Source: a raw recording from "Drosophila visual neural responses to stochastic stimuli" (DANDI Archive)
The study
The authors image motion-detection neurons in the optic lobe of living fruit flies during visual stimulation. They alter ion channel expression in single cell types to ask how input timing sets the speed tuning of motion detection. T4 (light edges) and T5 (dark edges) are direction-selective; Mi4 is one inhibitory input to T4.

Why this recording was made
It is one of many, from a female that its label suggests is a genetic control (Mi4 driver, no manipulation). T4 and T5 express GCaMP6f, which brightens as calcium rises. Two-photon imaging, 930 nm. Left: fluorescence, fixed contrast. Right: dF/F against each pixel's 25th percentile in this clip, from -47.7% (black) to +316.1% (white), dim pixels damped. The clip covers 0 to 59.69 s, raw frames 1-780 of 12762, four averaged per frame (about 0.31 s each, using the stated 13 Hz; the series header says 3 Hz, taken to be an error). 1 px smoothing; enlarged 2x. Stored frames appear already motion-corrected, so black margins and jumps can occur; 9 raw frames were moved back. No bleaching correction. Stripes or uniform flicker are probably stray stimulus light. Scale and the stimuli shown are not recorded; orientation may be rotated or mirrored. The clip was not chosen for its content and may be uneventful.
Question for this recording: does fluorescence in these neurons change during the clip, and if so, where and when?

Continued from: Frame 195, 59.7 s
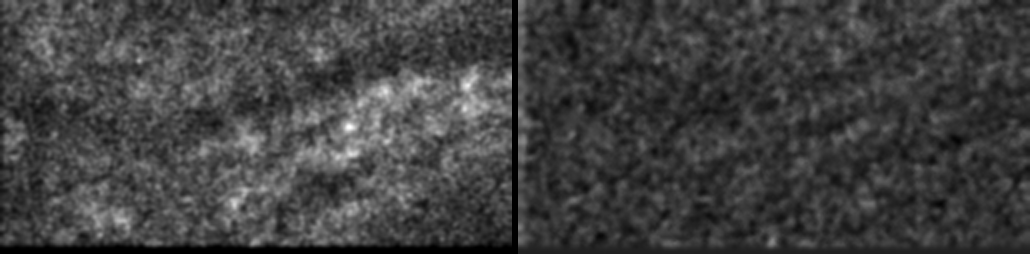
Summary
T4 and T5 neurons compare differently timed light or dark signals from neighbouring points in the fly's eye and, in other work, send direction-selective output to four lobula plate layers. Here their GCaMP6f-labelled neurites form parallel bands that may be such layers. Two stretches of the outermost band were active from 0.3 s, the clump strongest near 0.6 s, and faded by about 2.5 s while deeper bands stayed near rest. Three further responses began at 7.7, 32.0 and 56.6 s, about 24.4 s apart. Each started at one end of the neuropil, lit a compact deep body and then a deep terminal pair, and moved on to sites toward the bright outer-band cluster. During each, a field-wide rise set in, equal in dim and bright tissue, so it is stray light rather than calcium; it levelled off near 12.5 and 37.8 s and fell over several seconds from 20.6 and 45.5 s. The neurons responded during the brightening and were silent on the plateau and during the darkening. The stored image was displaced around 8.0-8.6 s and slipped slightly at other times, but the bands otherwise kept their resting texture, so movement alone probably does not explain the responses.

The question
Yes, fluorescence changes, in two ways. Local calcium responses probably occurred at 0.3-2.5 s on the outer band, and in sequences along the neuropil at 7.7-11, 32.0-38 and from 56.6 s to near the end. The same sites recurred, most bright groups faded at about the pace of the 0.6 s transient, and neighbours stayed fixed. The moments around 8.0-8.6 s are the least certain because of the displacement, and some movement may be mixed into the others. Separately, background light rose and fell on the same cycle without depending on labelling; the same slow cycle appears at similar times in other flies of the study. Between about 12.5 and 31.7 s and between 38.5 and 56.3 s the neurites were at rest. The stimulus is not recorded, so no response can be tied to motion direction or speed.

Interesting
First, terminals fired in a repeatable order: in the second cycle one end at 32.3 s, the deep pair at 32.9 s, a mid-band spot at 34.5 s and the outer-band cluster at 34.8 s. With light rising over the same seconds, a bright edge crossing retinotopic columns and driving T4 is a good candidate. Confidence is moderate. A stimulus log would test it, and an edge moving the other way should reverse the order or silence these layers.

Second, the cells ignored steady light and, here, the darkening. In other work T4 and T5 hardly respond to full-field flashes [PMC13211874], but T5 does respond to moving dark edges, so its silence may mean the dark phase lacked motion in these cells' preferred direction. Confidence is low to moderate; dark edges in four directions would test it.

Third, a process crossing the dim gap brightened at 10.5 s and again, with outer-band spots, at 37.5 s, perhaps one cell's axon and terminals. Confidence is moderate that it is active, low that it is one cell. A calcium-insensitive red marker would trace it and also test whether the fly's movements, locked to the stimulus, add to these signals.

